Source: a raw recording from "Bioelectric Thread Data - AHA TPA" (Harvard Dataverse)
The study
The authors seed fibrin threads with human iPSC-derived cardiomyocytes (WTC-GCaMP6f line), meaning them to carry excitation between pieces of heart tissue. The collection tests such threads alone, between engineered tissues and sutured into a perfused rat heart.

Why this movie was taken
It is one of several repeated trials, paced and unpaced, on a single preparation, so the trials are not independent. Two linear engineered heart tissues (upright bars) are bridged by a thread (crossbar), at day 2 of coupling. The left tissue is stimulated at 0.5 Hz: 4 pulses, at about 0.29, 2.29, 4.29 and 6.29 s, from the recorded trigger; a pulse does not imply a response. Left panel: raw fluorescence of the voltage dye di-4-ANEPPS (gamma 0.7). Right panel: the same view as -dF/F, 0-5%, black-purple-orange-pale yellow; the dye dims on depolarisation, so bright = depolarised. The whole recording is shown, 0-8.18 s, 409 frames of 20 ms, each averaged from 1 ms frames, so faster timing is lost. The change is against a running 2 s resting baseline, lightly smoothed and damped in dim areas. Motion is not corrected: edge flicker may be movement, and glow beside tissue scattered light. Use of a contraction blocker is not recorded; µm per pixel unknown.

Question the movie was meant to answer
When the left tissue is paced, where and when, if at all, does the voltage signal change in the two tissues and the thread?

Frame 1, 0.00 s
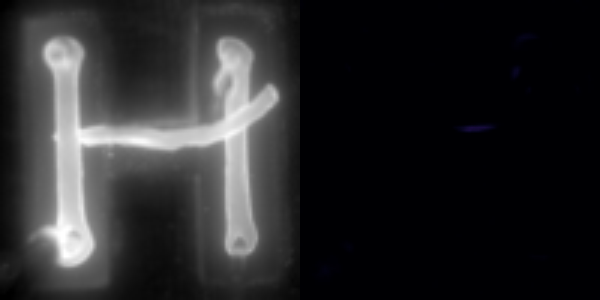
Two engineered heart tissues and the thread bridging them are at electrical rest, about 0.3 s before the first stimulus. Each tissue is a bar of cardiomyocytes, wider at its ends. The bridge is a fibrin thread seeded with human iPSC-derived cardiomyocytes; it meets the left bar near mid-length, crosses the right one and ends free beyond it.

In working cardiac muscle, a stimulus opens sodium channels, calcium current sustains the plateau, potassium currents repolarise the cell, and gap junctions pass depolarising current to the next cell. For the thread to carry a beat, its own cells must be joined this way, and must also have formed junctions with both tissues. After two days of contact that is uncertain: overlap in the image shows apposition, not coupling. Pacing the left tissue tests each step: capture there, entry into the thread, and exit into the right tissue.

di-4-ANEPPS stains both bars and the thread, but staining marks membrane, not excitability. The voltage map is almost empty, so neither tissue is visibly depolarised. The faint sliver along the thread's upper margin follows an edge and leaves the thread's width dark, so it is more probably slight movement or baseline error than an action potential.

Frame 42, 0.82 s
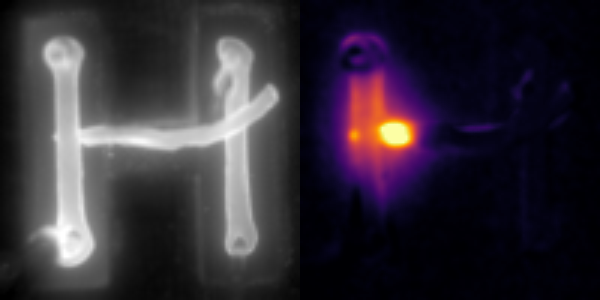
The stimulus has captured the left tissue. An action potential begins at its lower end about 0.1 s after the pulse and travels up the bar at a roughly steady pace, which fits cell-to-cell conduction rather than simultaneous field excitation. By now the wave has reached the upper bar while the lower end has gone dark again. Those first cells have therefore largely repolarised, probably as calcium current decayed and potassium current took over.

The front had reached the junction by 0.68 s, when the thread's root was still dark. Now the root is intensely bright, along with the stub of thread protruding on the bar's far side. Thread cells there have probably fired after a delay, as expected where a few junctions must charge new cells. The large fractional signal could reflect better dye response or added movement, not a bigger action potential.

Further along, the thread and right tissue show only faint edge signal, so transmission across the bridge is not yet demonstrated.

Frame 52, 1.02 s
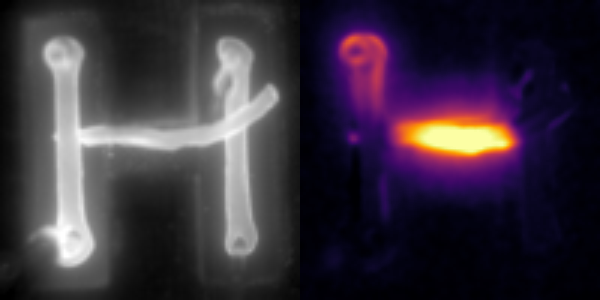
The thread's own cells are now conducting the action potential, which settles the second step: excitation has entered the thread from the left tissue and is crossing the bridge. Depolarisation fills the thread's full width, and its front advances without a visible stall, covering about 70% of the gap in 0.2 s to reach the near edge of the right tissue. That steady, one-way advance favours regeneration by sodium and possibly calcium current, relayed through gap junctions; passive spread would fade with distance. Accompanying contraction may still add to the large signal, and the halo around the thread is probably scattered light.

Recovery follows in the same order. The thread's root has begun to repolarise, the left bar near the junction is almost dark, and its upper end, which lit up last, is still depolarised. The right tissue shows only faint edge signal, so exit from the thread remains untested.

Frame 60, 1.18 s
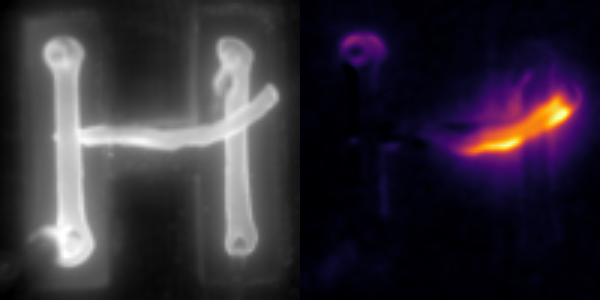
The action potential has run the rest of the thread, crossing over the right tissue between about 1.03 and 1.13 s and now firing the thread's free tip. Its front keeps moving throughout, but it slows by roughly a quarter from mid-gap to the right tissue's near edge, is slowest over the bar, and recovers some speed only in the free end. The thread may be losing current into coupled, resting cells where they touch, or fewer or less well-aligned thread cells may lie there. The thread's signal is weaker over the right bar and strong again beyond it, perhaps because resting tissue underneath adds fluorescence that does not change; the weaker signal also makes the front look as if it waits at the edge.

The right bar has not clearly fired: it shows only thin edges and a rising patch beside the crossing, which could be scattered light, movement or the first sign of a response. Exit may have failed, but the left junction also delayed transmission, so a late response is still possible.

Behind the front, thread cells repolarise from the root outward, and the left tissue's upper end is nearly at rest. Those recently fired cells are probably refractory, so the wave should die at the free end.

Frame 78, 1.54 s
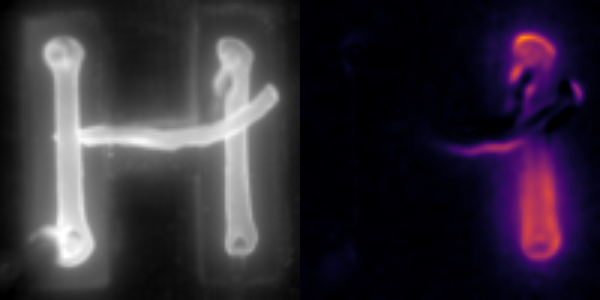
The right tissue has fired, so excitation has completed the route from left tissue through thread to right tissue. Its cells on both sides of the crossing reach half their signal at about 1.20-1.21 s, roughly 0.1 s after the thread's front passed over the bar's midline. The action potential then spreads both ways along the bar at a fairly steady pace, filling the nearer upper end by about 1.36 s and the lower end by 1.48 s. The exit is thus delayed rather than blocked, probably while a few junctions charged a larger mass of resting cells. An origin at the contact favours gap-junction coupling, although one beat cannot exclude a coincidental spontaneous beat or excitation by the thread's pull.

Recovery now starts near the crossing, where cells fired first, while both ends remain depolarised. The thread has largely repolarised; its persistent bright lower margin, paired with a dark upper one, probably reflects contraction shifting it. The left tissue stays at rest, so no wave has returned.

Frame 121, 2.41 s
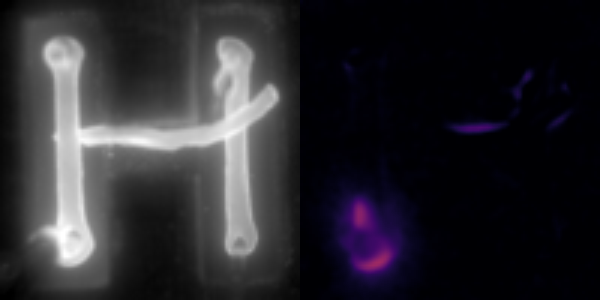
The second stimulus has captured the left tissue. About 0.12 s after the pulse at 2.29 s, cells at its lower end are depolarised while the rest of the bar, the thread and the right tissue stay dark. The similar site and delay to the first beat support true pacing over a chance spontaneous beat. The dimmer gap between the two lit patches coincides with the very brightly stained end, where unchanging fluorescence may dilute the signal, so it need not mean two origins.

Before this, the right tissue repolarised from the crossing toward its ends, in the order it had fired; its lower end was half recovered at about 1.68 s and at rest by about 1.75 s. Rims lingering at the upper end until about 1.9 s probably reflect slower mechanical relaxation. No wave then appeared anywhere until the pulse, arguing against re-entry and giving sodium channels time to recover. The sliver on the thread's upper margin returned and held steady at rest, supporting a positional or baseline error.

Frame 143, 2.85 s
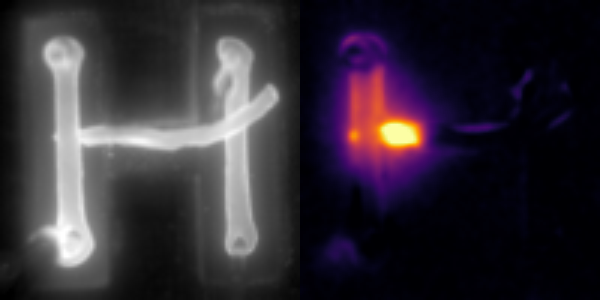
The second beat is entering the thread by the same route and on nearly the same schedule as the first. The action potential climbs the left bar and reaches the junction between 2.63 and 2.71 s. Thread cells begin to light at the root at 2.77 s, after the wave has already passed up the bar, and by 2.85 s the root and far-side stub are lit. The repeated delay of about 0.1 s suggests a stable property of this contact, probably weak coupling. Farther along, the thread and right tissue have not yet fired.

The lower bar, having fired first, probably also contracts first: before the thread fires, its root and the bar's upper end show paired bright and dark edges consistent with being pulled downward. Pull by the tissue thus remains a possible trigger, though root firing soon after the electrical wave arrives fits current transfer more simply. The bar's lower end is largely repolarised, roughly 0.3 s after firing.

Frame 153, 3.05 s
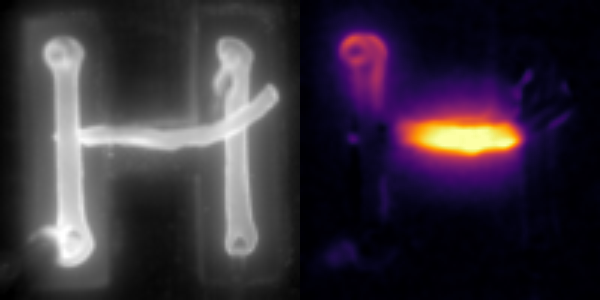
The thread is conducting its second action potential toward the right tissue, now reaching that tissue's near edge about 0.75 s after the pulse, within a frame of the first beat. Its front advances without a stall, fastest across mid-span, then slower and tapered at the edge. The repeated slowing suggests a lasting local feature, such as current loss into resting neighbours or sparser cells, rather than a chance effect of one beat. The right bar still shows only faint edges, so the second exit is untested.

Behind the front, root cells begin dimming by about 2.95 s, are half recovered by 2.99 s, about 0.24 s after firing, and are almost at rest now. At this conduction speed, the depolarised stretch nearly spans the gap. The left bar's upper end lit by about 2.91 s and is fading, while cells near the junction are already dark. The thread has not visibly re-excited them, probably because they were still refractory while its root was depolarised.

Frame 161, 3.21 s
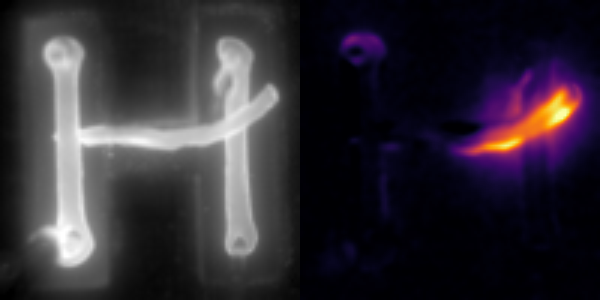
The thread has carried its second action potential to its free tip, about 0.9 s after the pulse, within a frame of the first beat. The front does not stop at the right tissue's near edge: it crosses from that edge at about 3.05 s to the bar's far edge at about 3.14 s, again slower over the bar than in mid-gap or the free end. This repeats the first beat, pointing to a fixed local property of the contact, such as current loss or uneven cell density.

The right tissue may just be starting to respond. Signal immediately above the crossing has been climbing while the glow over the gap fades, but below the crossing it has barely risen, so scattered light or movement from the thread's free end still competes with an early response.

Mid-span thread cells repolarise behind the front, and their surrounding halo fades with them, supporting scattered light as its source. The persistent bright lower margin beside a dark upper one suggests contraction is displacing the thread, so the apparent tail may not mark recovery exactly. The left tissue's upper end is nearly at rest.

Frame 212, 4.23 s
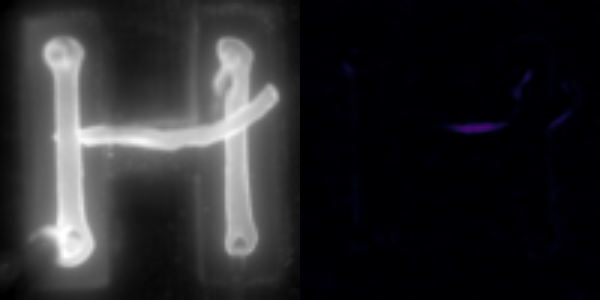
The right tissue has fired for the second time, so both pulses so far have completed the route through the thread. By 3.37 s, about 1.1 s after the pulse, its upper end is fully depolarised while a front is still moving down the lower bar. By 3.55 s the lower end is lit and cells near the crossing are recovering. The same spread from the contact, on nearly the same schedule as the first beat, makes a coincidental spontaneous beat unlikely, though it does not separate gap-junction current from mechanical triggering.

The thread's free end repolarises between 3.37 and 3.55 s without sending a wave back. Its paired bright and dark margins outlast the electrical wave, then fade by about 3.73 s as the upper sliver returns. This fits a thread displaced by contraction, probably its own and the right tissue's, then relaxing to its resting position.

Most of the right tissue is repolarised by 3.73 s, and only edge signals remain at 4.23 s. All parts are electrically quiet just before the third pulse, probably with sodium channels recovered.

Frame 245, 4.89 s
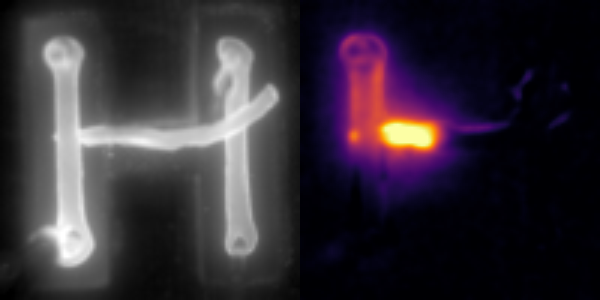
The third pulse has captured the left tissue, and its action potential is already running down the thread. The bar's lower end is depolarised by 4.45 s, the wave reaches the junction at about 4.67 s, and root cells begin to fire by 4.77 s. These delays closely match those of the first two beats, so pacing is one-to-one so far, and the roughly 0.1 s lag at the contact shows no visible lengthening or failure, suggesting that 2 s is long enough for recovery. Now the thread is depolarised across its width over more than a third of the gap, while the rest of it and the right tissue have not fired.

The root shows its downward-pull edges by 4.57 s, just before the electrical wave arrives, yet fires only about 0.2 s later. Firing therefore follows the wave's arrival more closely than the start of the pull, modestly favouring junctional current over stretch, though delayed stretch activation remains possible. The lower bar has largely repolarised, while its upper end has just fired.

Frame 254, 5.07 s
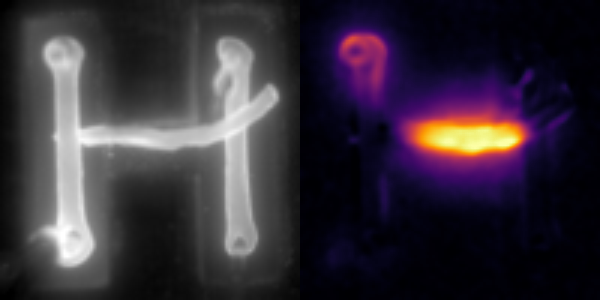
The thread's cells are relaying their third action potential up to the right tissue, whose near edge the front reaches by 5.05-5.07 s, about 0.77 s after the pulse. This is within a frame or two of beats one and two, so it is not evidence of progressive slowing. The advance is steady until about 4.97 s, then slows over the last part of the gap and tapers. The slowing therefore starts before the overlap, favouring sparser or less aligned cells there, although current loss into the right tissue may add to it at the edge.

Root cells, fired at 4.77 s, begin dimming by about 4.95 s and are largely repolarised now, while the left bar's upper end fades without being re-excited.

Fine paired edges appear in the overlap from about 4.97 s, ahead of the front, probably because contracting thread is tugging on its unfired end. The right tissue is pulled yet still unfired, so its exit is again untested.

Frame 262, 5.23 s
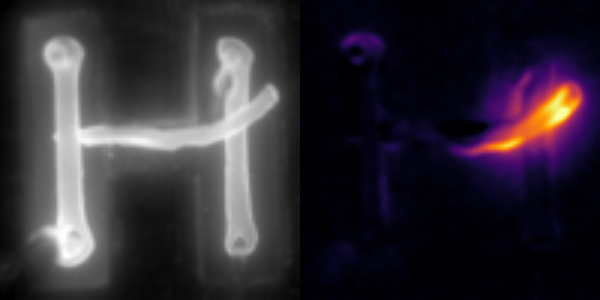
The thread has relayed its third action potential over the right tissue and into its free end, whose tip fires about 0.91 s after the pulse. The front crosses from the tissue's near edge at about 5.05 s to its far edge at about 5.14 s without stopping, slower over the bar than in mid-gap, so the local slowing recurs on every beat. Counted from capture of the left tissue, the tip fires after 0.80 s on all three beats to within about 10 ms, so conduction to the tip is essentially unchanged.

Behind the front, mid-span cells have repolarised, leaving a thin tail on the lower margin beside a dark upper one, again probably contraction shifting the thread.

The right bar is probably just beginning to fire. Over the last two frames signal climbs steeply on both sides of the crossing, while the glow over the gap is fading and that around the free end is levelling off, so scattered light explains it poorly; the thread's tug could still contribute. Most of the bar remains at rest. The left tissue's upper end is almost at rest.

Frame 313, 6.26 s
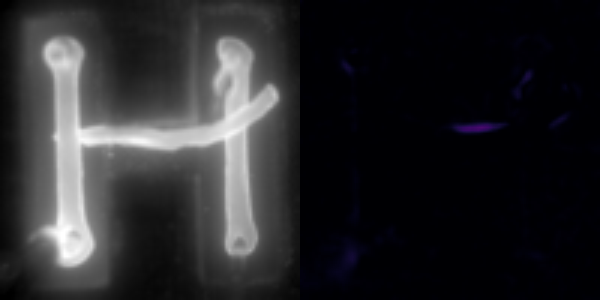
The right tissue has fired for the third time, so all three pulses so far have crossed the bridge one-to-one. By 5.41 s, 1.12 s after the pulse, its upper end is depolarised and the front has nearly reached the lower end, which is lit by 5.57 s. This repeats the earlier spread from the contact. The cells beside the crossing reach half their signal at about 5.23 s, roughly 0.25 s after the thread began tugging at the overlap but only about 0.1 s after the electrical front crossed. That modestly favours junctional current over stretch here too, without excluding stretch.

Repolarisation starts near the crossing and reaches the lower end last, leaving the bar mostly recovered by 5.73 s. Rims at the upper end and thread tip fade more slowly, probably as the muscle relaxes. The thread's free end recovers without sending a wave back, and the left tissue stays quiet. By 6.26 s, just before the fourth pulse, only the usual edge signals remain, so all parts are at rest and probably excitable again.

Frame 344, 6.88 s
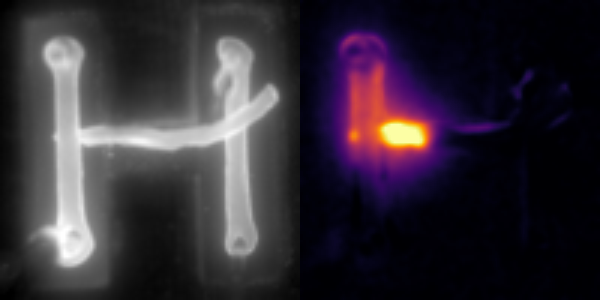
The fourth pulse has captured the left tissue, and its action potential is again entering the thread, so pacing into the thread stays one-to-one for all four beats. By 6.36 s, 0.07 s after the pulse, the first clear signal is a small patch of cells in the lower bar, just above the brightly stained end. The far rim of that end follows within about one frame, by 6.38 s, and the two patches then grow and join up. The stimulus therefore excites a local region at the end of the bar, with current then relayed upward between cells; one origin hidden beneath the bright end, or two nearly simultaneous ones, would both fit.

The wave reaches the junction at about 6.68 s, and root cells start firing by 6.78 s, while the bar's front is already well beyond them. The contact delay is still about 0.1 s, with no sign of progressive fatigue there. Root pull edges again precede the wave, at 6.58 s. By 6.88 s thread cells are depolarised across nearly a third of the gap and the far-side stub is lit.

The lower bar has largely repolarised as its upper end fires. The right tissue has not yet fired.

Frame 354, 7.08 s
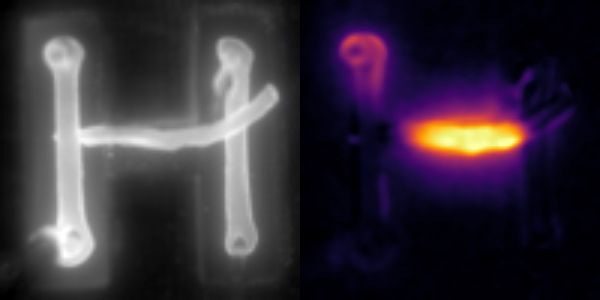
The thread's cells are relaying the fourth action potential across the gap, reaching the right tissue's near edge at about 7.06-7.08 s, 0.77 s after the pulse. The same point fired about 0.02 s earlier on the first beat, but more than half of that shift is already present when the left tissue is captured. From capture to near edge, the wave has taken about 0.63-0.64 s on every beat, lengthening by less than 10 ms, so conduction along the bar and thread is nearly constant.

The front advances fast until about 6.98 s, then slows and narrows before the overlap. Its recurrence at the same place again suggests a local limit, such as sparser or poorly aligned cells, with possible current loss at the edge.

Root cells dim by 6.98 s and are largely repolarised by 7.08 s. The left bar's upper end, fully lit by about 6.94 s, is fading without re-excitation. Fine edges in the overlap by 7.04 s probably reflect the thread's tug; the right tissue has not visibly fired.

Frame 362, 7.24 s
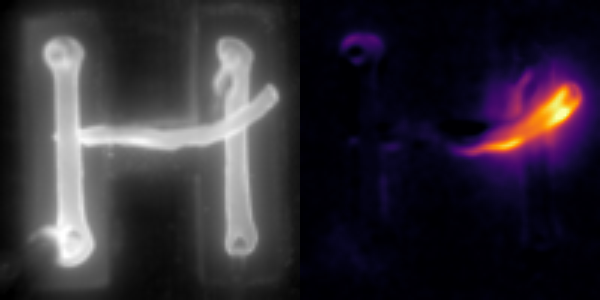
The thread has relayed its fourth action potential over the right tissue to its free end. The front passes the near edge at about 7.06 s, the bar's far edge at about 7.15 s and the tip at about 7.21 s, 0.92 s after the pulse, moving continuously but slowest over the bar. Tip arrival was 0.90 s on beat one, and most of the 0.02 s difference is already there at capture of the left tissue, so the train shows no more than about 10 ms of slowing. Transmission itself has not failed.

Cells over the right bar again give a weaker signal than those in the free end, supporting dilution by resting tissue beneath. Mid-span cells repolarise behind the front; the dark upper margin emerging between 7.18 and 7.22 s probably marks contraction shifting the thread.

The right bar is probably just beginning to fire beside the crossing. Signal climbs steeply on both sides of the thread while the glow over the gap fades and that around the tip has levelled off, so scattered light explains it poorly, though tugging may add to it. The rest of the bar is still at rest. The left bar's upper end is nearly at rest.

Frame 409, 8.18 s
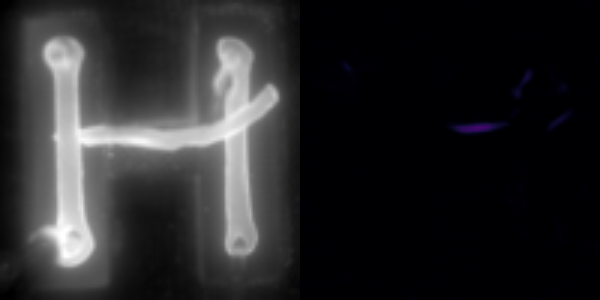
The right tissue has fired for the fourth time, so every pulse in this recording has crossed from left tissue through thread to right tissue. By 7.40 s, 1.11 s after the pulse, its upper end is depolarised and the front is nearing the lower end, which is lit by 7.56 s while cells near the crossing recover. This position nearly matches beat three, so any slowing in the thread has not visibly compromised exit.

Most of the bar is repolarised by 7.70 s, with its lower end last. The thread's free end recovers by 7.56 s without a returning wave. The thread's bright lower margin fades as its upper sliver returns by 7.86 s, again suggesting relaxation after contraction.

By 8.18 s all parts are electrically quiet. Four ordered, one-to-one responses strongly support functional coupling at day 2, most simply through gap junctions. They do not exclude stretch-triggered firing, test the reverse direction or faster pacing, or extend beyond this preparation.

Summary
The two tissues and the thread behaved as one excitable path. In cardiomyocytes, sodium and calcium currents depolarise each cell, gap junctions pass current onward, and potassium currents restore rest. Each pulse (0.29, 2.29, 4.29, 6.29 s) was followed, about 0.1 s later, by an action potential at the left tissue's lower end. It climbed the bar, reached the thread contact at roughly 0.35 s and, after about 0.1 s more, fired the thread's root. The thread's cells relayed it to the right tissue's near edge 0.74-0.77 s after the pulse and to the free tip by 0.90-0.92 s. The right tissue fired beside the crossing at 0.91-0.95 s (1.20 s on beat one) and at its lower end at 1.14-1.17 s. Each part recovered roughly in the order it fired, no wave returned, and everything was quiet between beats, including at 4.23, 6.26 and 8.18 s. Remaining edge signals probably reflect movement or baseline error.

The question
Voltage changed in both tissues and the thread after all four pulses, always in the order left tissue, thread, right tissue. The movie answers where and when clearly, to within about a 20 ms frame. Beat one shows the sequence: left tissue and root at 0.82 s, thread at 1.02 s, free end at 1.18 s, right tissue at 1.54 s. Later right-tissue responses begin beside the crossing at about 3.2, 5.2 and 7.2 s and fill much of the bar by 3.37, 5.41 and 7.40 s. How excitation crosses the contacts is answered only partly. Ordered one-to-one timing favours gap-junction current, but contraction could trigger firing by stretch, and movement distorts thread margins and recovery times. These are four beats in one preparation. In an unpaced trial of the same preparation, spontaneous beats that began low in the left tissue crossed in the same order, so crossing does not depend on the stimulus.

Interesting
Excitation waits about 0.1 s at the left contact and about as long at the right, on every beat. Few junctions feeding many resting cells could explain this: in ventricular cell pairs, delay grows with junctional resistance until conduction blocks [PMC12740972]. Tugging also precedes firing, however. The delay is fairly certain; its cause is not. Pacing with and without a contraction blocker, then a gap-junction blocker, plus connexin-43 staining, would separate these.

The thread's front is fastest in mid-gap, slows by about a quarter near the right tissue and is slowest over it, then speeds up somewhat in the free end, on every beat. Sparser or misaligned cells, or current loss, could cause this, although light from the bar beneath makes speed over the overlap less certain. Cell-density imaging and remapping after detaching the right tissue would test it.

Conduction hardly changes across the train: from capture on the left to the right tissue's lower end takes 1.04-1.05 s, about 10 ms longer by beat four. Rate may matter more. In the unpaced trial, beats about 0.9 s after the previous one took about 0.42 s from lower left bar to root, against about 0.27 s for beats after longer rests. Pacing at stepped rates would test this.

The thread's root is half recovered about 0.24 s after firing, against roughly 0.3 s in the lower left bar. Thread cells may have briefer action potentials, but movement makes this uncertain. Microelectrodes or ratiometric imaging with contraction blocked would test it.

